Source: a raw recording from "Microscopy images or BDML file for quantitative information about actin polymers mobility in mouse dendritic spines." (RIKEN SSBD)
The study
Cultured mouse hippocampal neurons are imaged before and after glutamate uncaging, a protocol for inducing structural long-term potentiation of spines, to ask how actin filaments affect the movement of large molecules inside spines. The collection compares soluble fills and several EGFP-tagged proteins, some with ADF/cofilin or control shRNA.

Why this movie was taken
It is one short example series of a neuron (12-15 days in vitro) expressing Tiam1QK-deltaPHnCCEx-EGFP, mCherry and control shRNA. Tiam1QK is a mutant of the Rac1 exchange factor Tiam1, here lacking the PHn-CC-Ex region; the collection also has Tiam1QK-EGFP without this deletion. Left: EGFP-tagged protein. Middle: mCherry cell fill. Right: merge, EGFP green, mCherry magenta. Channel identity is inferred. Each panel is 17.7 µm wide (0.046 µm per pixel). There are 5 unevenly spaced frames, apparently maximum projections. Uncaging is at time 0; frames 1-2 are inferred to precede it and frame 3 to be at about +1 min. The archive lists only -10, +1, +15 and +30 min, so exact times are unknown. The target spine is unmarked. Black edges are probably drift-correction padding. Contrast is fixed per channel, gamma 0.7, lightly smoothed, without bleach correction; bright areas may be saturated.

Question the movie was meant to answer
Do spine shape and the distribution of the truncated Tiam1 mutant, relative to the mCherry fill, differ before and after uncaging, and if so where and when?

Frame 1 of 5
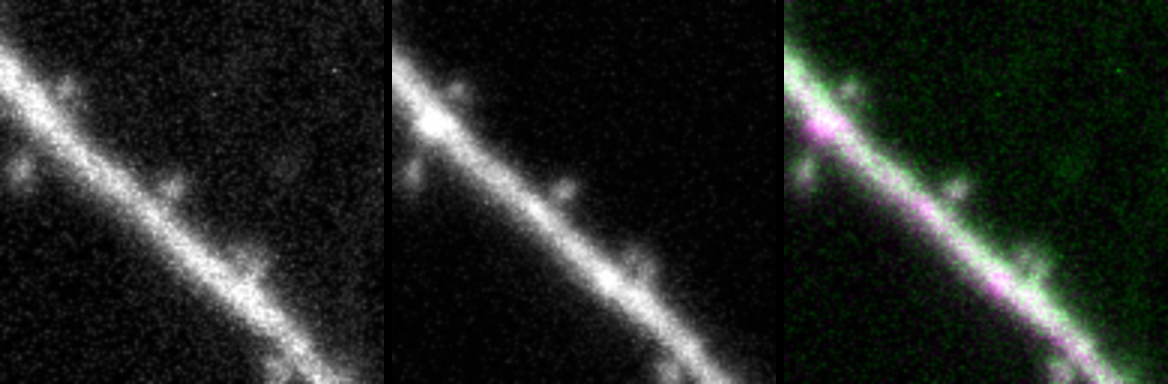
A stretch of hippocampal dendrite is at rest here, carrying about five short spines, the actin-filled protrusions that receive most excitatory synapses. Several heads stand close to the shaft. One on the lower flank looks detached, probably because its neck is too thin to resolve.

In other work, strong glutamate input opens NMDA receptors, and the calcium that enters activates CaMKII. Rac1 activators such as Tiam1 then promote branched actin assembly, which enlarges the spine head within minutes. Tiam1's PHn-CC-Ex region is known to help dock it at membranes and bind scaffold partners. A mutant lacking it should therefore have fewer anchors, and its retention in a stimulated spine would depend more on its other contacts or on how the actin meshwork hinders its movement. Uncaging will test this, with mCherry reporting accessible volume.

For now the truncated Tiam1 behaves much like a soluble protein. It fills the shaft and enters the spines roughly in proportion to mCherry, with no head standing out as clearly enriched. The mCherry-rich spots inside the shaft are probably local mCherry accumulations, perhaps in lysosomes, rather than sites that exclude Tiam1. Because the shaft may be saturated, the spine heads give the more useful baseline.

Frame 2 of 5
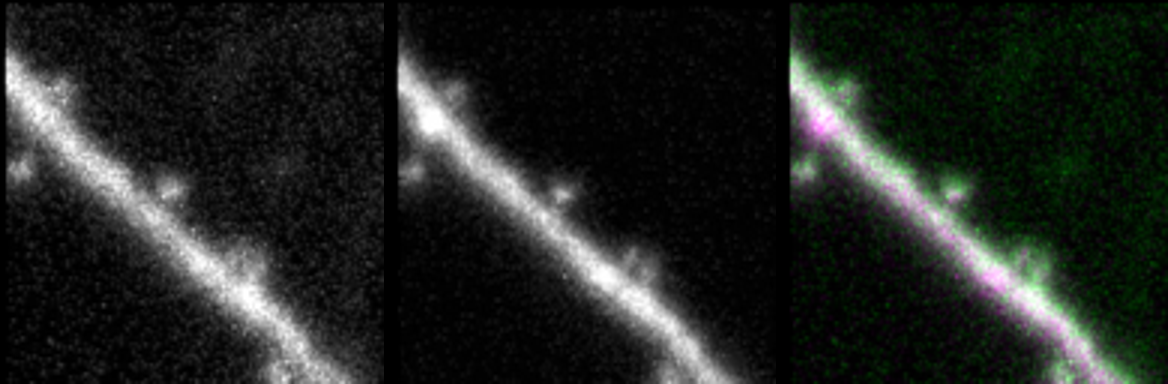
The dendrite is still at its inferred pre-stimulus baseline, and its spines persist with only slight reshaping. The spine midway along the upper flank has a somewhat rounder head with a clearer gap from the shaft, though its mCherry content is unchanged. Its neighbour further along looks more lobed, with two short prongs in mCherry. In other work, unstimulated spines fluctuate like this as actin filaments turn over in the head, though a small tilt or focus difference could do the same.

Truncated Tiam1 still fills the shaft and reaches every spine head. Relative to mCherry it is about 10% stronger in the middle spine, but the neighbour further along rises almost as much, so I would treat this as the range of baseline variation rather than recruitment. Any enrichment after uncaging has to exceed it.

The largest mCherry-rich spot stays at the same place in the shaft, but the one near the far neighbour has shifted about 0.3 µm towards the middle spine, and a smaller spot near the middle spine's base has faded. A mixture of parked and slowly moving organelles, perhaps lysosomes, fits better than freely diffusing fill.

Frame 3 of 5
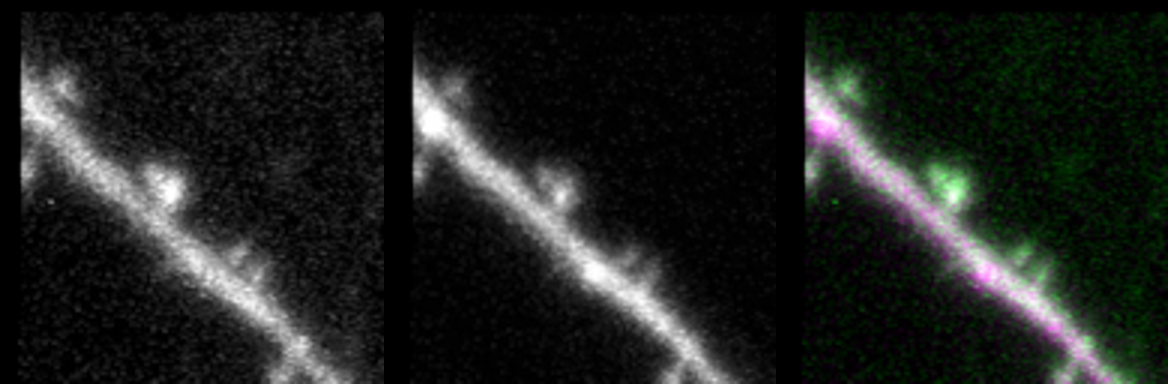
The middle spine on the upper flank has swollen sharply, identifying it as the probable uncaging target. Its mCherry content, which follows volume, is about 2.5 times baseline, and the head now has a side lobe on the near side, while the neighbouring spines show no comparable growth. In other work, calcium and CaMKII signalling drive this early expansion: cofilin severs filaments, and Rac1 and Arp2/3 promote new branched actin that pushes the membrane outward. Endogenous exchange factors could drive that here, so the swelling need not depend on the truncated mutant.

Truncated Tiam1 rises about threefold in this head, so its ratio to mCherry is roughly a quarter above baseline, while the neighbours' ratios stay close to theirs. The main part of the head is brightest, but mCherry peaks there too; relative to mCherry, the excess is at least as strong in the side lobe. Extra volume alone would raise both signals together, so the mutant is probably being retained. Losing PHn-CC-Ex therefore does not abolish early enrichment. Remaining contacts, perhaps with activated CaMKII, which Tiam1 can bind (PMC10642921), or a denser actin meshwork slowing its exit could hold it there; this frame cannot separate them.

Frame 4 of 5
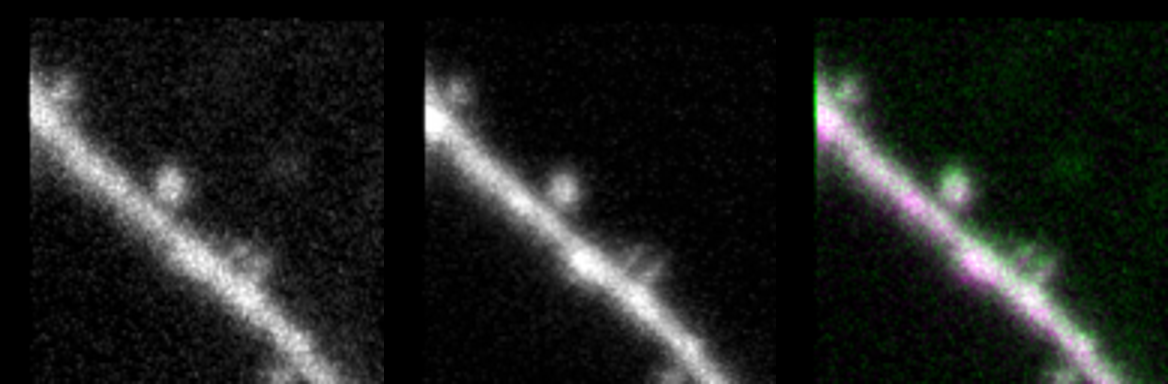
The stimulated spine changes shape but keeps most of its added volume: by this later frame, probably about +15 min, the side lobe is gone and a compact, round head remains beside the shaft, with mCherry about a sixth lower than in the previous frame and still about twice baseline. In other work, swelling peaks within minutes and then settles to a lasting enlargement, typically 70-100% in volume at 15-60 min (PMC5011767), as some newly built actin disassembles and the rest is stabilised. The lost lobe was probably such short-lived actin, with its contents partly redistributed into the rounder head, though a tilt of the head could hide part of it.

Truncated Tiam1 has fallen more than mCherry in this head, by over a third, so their ratio is back at its baseline value. The faint Tiam1 rim on the outer edge comes from a small offset between the channels. Fading of EGFP alone is unlikely, because Tiam1 in the shaft remains bright. The early retention was therefore reversible while the enlargement lasted. Weak remaining contacts may have let go, or a loosening actin meshwork may have let the protein diffuse out. The neighbouring spines still in view show no comparable change.

The mobile mCherry-rich spot in the shaft has moved about 0.7 µm closer to the stimulated spine, and another has appeared near that spine's base, which fits organelle transport.

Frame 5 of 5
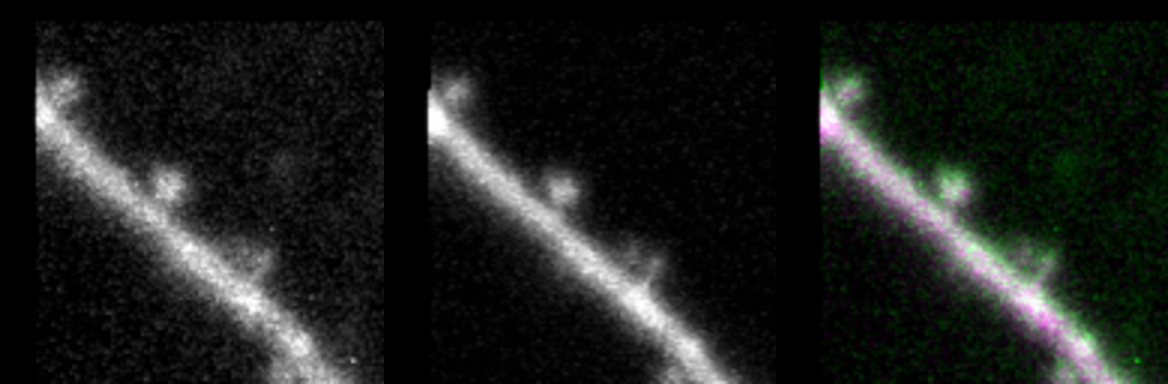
The stimulated spine has settled: by this last frame, probably about +30 min, its compact head persists at about the same size, with a slightly less even outline and no return of the side lobe. Its mCherry content is still about 1.9 times baseline, so a substantial part of the enlargement has lasted, as expected of structural potentiation. Most of the side lobe's loss came before frame 4.

Truncated Tiam1 shows no second accumulation. It is also about 1.9 times baseline, so it matches the enlarged volume and its ratio to mCherry lies within the baseline range; no retained pool is resolved. In this one spine, losing PHn-CC-Ex permits early enrichment, and the enlargement outlasts it; whether the deletion shortens retention needs comparison with Tiam1QK-EGFP.

The neighbour further along, which already had two prongs at baseline, now shows its far prong as a thinner, more distinct protrusion without a change in total volume, probably ordinary actin-driven remodelling. The mobile mCherry-rich spot in the middle of the shaft is no longer distinct, while the largest one stays in place at the edge of the view, which fits a mixture of moving and parked organelles.

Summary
Dendritic spines hold excitatory synapses, and actin sets their size. In other work, glutamate-driven calcium entry activates CaMKII, and Rac1 activators such as Tiam1 promote branched actin that enlarges the head. Here the truncated Tiam1 mutant was followed beside mCherry, which reports accessible volume. At the inferred baseline (frames 1-2, before time 0), the mutant filled shaft and spines much like mCherry, with small fluctuations. By frame 3 (about +1 min), the middle spine, the probable target, had swollen into a lobed head with about 2.5 times its baseline mCherry and about three times its baseline mutant. By frame 4 (probably +15 min), the side lobe was gone, but a compact head kept about twice the baseline mCherry, and the mutant's excess had disappeared. Frame 5 (probably +30 min) was similar, at about 1.9 times baseline in both signals. Enlargement therefore lasted while the extra retention was brief. Neighbouring spines changed shape without comparable swelling. Remaining contacts or a temporarily denser actin meshwork could explain the retention.

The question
Answered for this one spine. Spine shape and mutant distribution both differ after uncaging, mainly in the middle spine. Frames 1-2 against 3 show swelling and a mutant-to-mCherry ratio about a quarter above baseline; in frames 4 and 5 the ratio is back in the baseline range while about 1.9-2.1 times the baseline volume remains. Neighbouring spines keep nearly their baseline ratios in frame 3; the shaft's Tiam1 signal is lower there, so a small general change is possible, but the target stands out. The faint Tiam1 excess along outer edges is a channel offset, present before uncaging too. In the companion Tiam1QK-EGFP series, the swollen spine shows much the same course: about 2.7 times baseline volume with a ratio up by about a quarter, then about 1.8-1.9 times with the ratio near baseline. One pair of spines therefore gives no sign that the deletion changes early enrichment or its loss, but cannot exclude it. Unmarked targets, uncertain times and possible saturation in the shaft limit the answer.

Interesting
1. The mutant was uneven within the swollen head (frame 3). Its brightest part was also the mCherry-brightest, so probably thicker, but its excess over mCherry was larger in the dimmer side lobe, the part lost by frame 4. That lobe could hold newly branched actin or local binding sites; movement between channel exposures could contribute. Confidence is low to moderate. Test with EGFP/mCherry ratios in single optical sections alongside an actin label.

2. The neighbour farther along showed two short prongs already before uncaging (frame 2), then a thin, distinct far protrusion (frame 5), with little change in volume after frame 2. The early start favours ordinary turnover over a response to signals spreading from the target, though a later contribution is possible. Test with mock uncaging and measurements at different distances.

3. One mCherry-rich spot in the shaft shifted about 1.4 µm towards the stimulated spine between frames 1 and 4 and was no longer distinct in frame 5. Its shift had begun before uncaging (about 0.3 µm between frames 1 and 2), so stimulation is not needed to explain it. It could be a lysosome or other organelle moving along microtubules; its identity is a guess. Test with a lysosome marker, faster imaging and unstimulated controls.

